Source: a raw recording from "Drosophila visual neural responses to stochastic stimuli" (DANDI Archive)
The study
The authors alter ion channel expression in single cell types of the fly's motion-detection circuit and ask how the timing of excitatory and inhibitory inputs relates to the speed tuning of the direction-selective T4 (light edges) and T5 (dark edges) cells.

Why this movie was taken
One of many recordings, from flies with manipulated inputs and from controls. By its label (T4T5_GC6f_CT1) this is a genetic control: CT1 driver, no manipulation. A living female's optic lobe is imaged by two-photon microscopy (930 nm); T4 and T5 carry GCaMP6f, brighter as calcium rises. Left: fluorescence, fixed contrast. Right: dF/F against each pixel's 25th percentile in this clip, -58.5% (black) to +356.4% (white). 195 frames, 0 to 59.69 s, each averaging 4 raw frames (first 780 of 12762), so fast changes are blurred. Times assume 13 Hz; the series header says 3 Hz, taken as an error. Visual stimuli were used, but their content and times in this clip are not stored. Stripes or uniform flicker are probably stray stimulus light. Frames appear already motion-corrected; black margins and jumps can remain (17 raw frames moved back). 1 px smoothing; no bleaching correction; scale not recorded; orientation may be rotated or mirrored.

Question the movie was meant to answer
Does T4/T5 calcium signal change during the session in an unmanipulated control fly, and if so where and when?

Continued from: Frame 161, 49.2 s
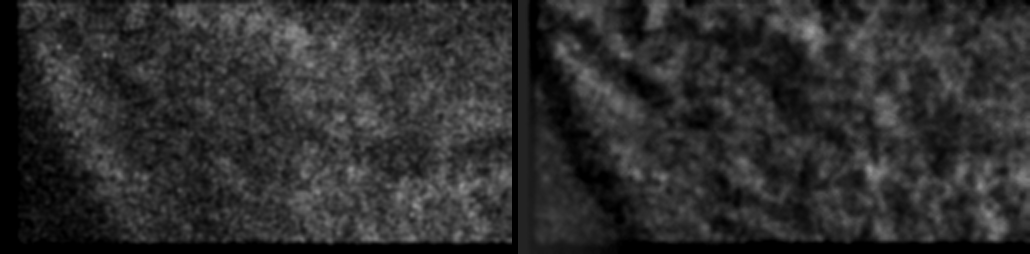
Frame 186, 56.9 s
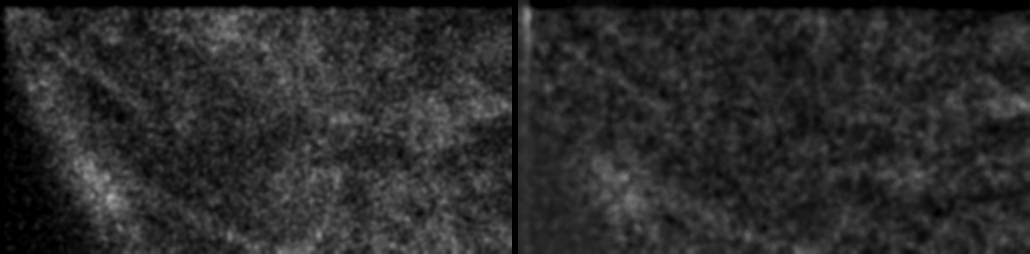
The field returns to near its usual position, stray light falls back to its starting level, and local GCaMP6f signals reappear in T4/T5 neurites. The paired dF/F gain and loss are gone by 49.5 s, supporting displacement as their cause; another large shift spoils 50.8 s. Upper oblique-band neurites brighten at 50.2 s and again around 51.7 to 52.0 s, by about half, but these shifts make activity and focus hard to separate.

At 53.5 s a small branched signal lights in the far lower part of the broader patch, about half above rest, and is gone by 54.2 s. The anatomy is steady, and a control with a closely matching field lights nearly the same site at 52.6 to 53.2 s, so a brief calcium transient is likely. At 54.5 s two thin processes stand out, one just inside the edge band and one near the upper oblique band. They are probably axons, though they soon weaken to traces, so brief entry into focus is possible.

From 56.6 s, before any visible shift, a lower stretch of the edge band brightens, and by 56.9 s it glows with no dark partner. This favours calcium entry into several overlapping neurites. A weaker rise of the same stretch came at 32.0 to 32.6 s, shortly before the second episode. No bright oblique-band cluster accompanies it here, and a small shift begins now.

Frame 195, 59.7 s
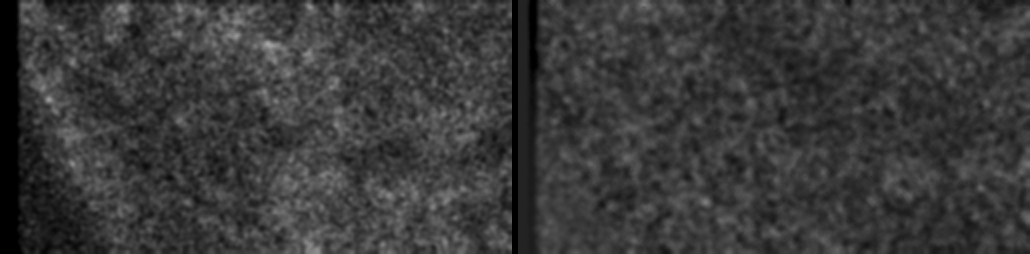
T4/T5 neurites show one more brief local signal, and the clip ends with the population near resting calcium as a third light stimulus probably begins. The edge band's glow collapses by 57.2 s as the tissue shifts, and no signal travels along either layer, so it was at most a brief transient.

At 58.5 s a small group of neurites at the far border brightens strongly, to about twice rest. It leaves only a weak trace at 58.8 s and little by 59.1 s. Calcium entering one or a few cells could do this, but the border cuts the group off and the motion-correction margins are changing, and a control with a closely matching field shows nothing there, so movement is equally plausible.

From about 58 s the background climbs again, in the cell-free corner too, and typical dF/F reaches about +30% at 59.7 s. This is the third rise, about 24 to 25 s after each of the previous starts. The clip stops within two seconds of it, so a third travelling response may simply not have begun in these cells.

Overall, the episodes near 12 and 34 s remain the best evidence that this control's T4/T5 calcium changes: local, brief, travelling, and each tied to a rise in stray light. Without a stimulus record, the motion itself and the part played by CT1 inhibition remain inferred.

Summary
T4 and T5 neurons compare excitation and inhibition arriving from neighbouring points in visual space, and calcium enters when edges move in their preferred direction. CT1 provides part of the inhibition. In this control fly the GCaMP6f-labelled layers were near resting calcium for most of the minute.

Stray light, equally strong in the cell-free corner, rose over 4 to 5 s from about 8.3 and 33.5 s, stayed high (about +80 to +90% dF/F), fell again by about 25 and 50 s, and began a third rise near 58 s. This is not calcium; it probably follows the brightness of the screen.

Two brief multi-site episodes came during the two full rises. From 11.4 to 13.2 s, activity passed from a cluster inside the edge band to a branched arbor and the lower border, while the edge band's signal ran downward. From 33.8 to 35.7 s, a lobed cluster, a curved patch and the lower edge band lit first, and activity then ran to the upper ends of both bands. Thin processes, probably axons, briefly joined these layers.

Smaller candidates occurred at 0.6, 21.5–22.8, 24.6–24.9, 27.4–28.6, 46.5–47.4, 53.5 and, less securely, 56.9 and 58.5 s. Displacement dominated at 48.6–49.2 s.

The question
Yes: T4/T5 calcium signal changes, but briefly and locally, with no lasting trend. The strongest changes are at 11.4–13.2 s and 33.8–35.7 s, along the edge and oblique bands. Both survive removal of the stray light. A second recording of this genotype, whose field closely matches this one, repeats both episodes at the same places within about 0.3 s, and a third control with a different field is active at the same times. A shared stimulus explains this better than focal shifts, although small shifts blur individual steps. After 35.1 s the tissue sits lower while the activity had moved up, so displacement did not create that sweep.

What was on the screen is inferred only from stray light. The cells cannot be sorted into T4 and T5, and nothing here measures CT1's contribution. The 13 Hz timing also makes the speeds provisional.

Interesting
1. The two episodes run in opposite directions and are mirrored in time. An upper oblique-band site is active about 2.7 s into the first light rise and 1.5 s into the second; a lower site, about 3.5 s and 0.5 s. Both pairs sum to about 4 s, as expected if light edges crossed the screen in about 4 s in opposite directions. Confidence is moderate. Test by aligning the stimulus record.

2. The edge and oblique bands progress together, linked by thin processes (12.6, 34.5–34.8 s). These may be retinotopically matched dendrites and terminals of the same cells. Confidence is high for matched timing, low for shared identity. Test by sparse labelling, neuropil markers and local receptive-field mapping.

3. Small signals also appear as the light falls. Those at 24.6–24.9 and 46.5–47.4 s have counterparts in the matching control, so they may be T5 responses to dark edges; the 21.5–22.8 s transient has none in two controls and may be spontaneous. Confidence is low to moderate. Test with separate T4 and T5 labelling, recording in darkness, and CT1 silenced.

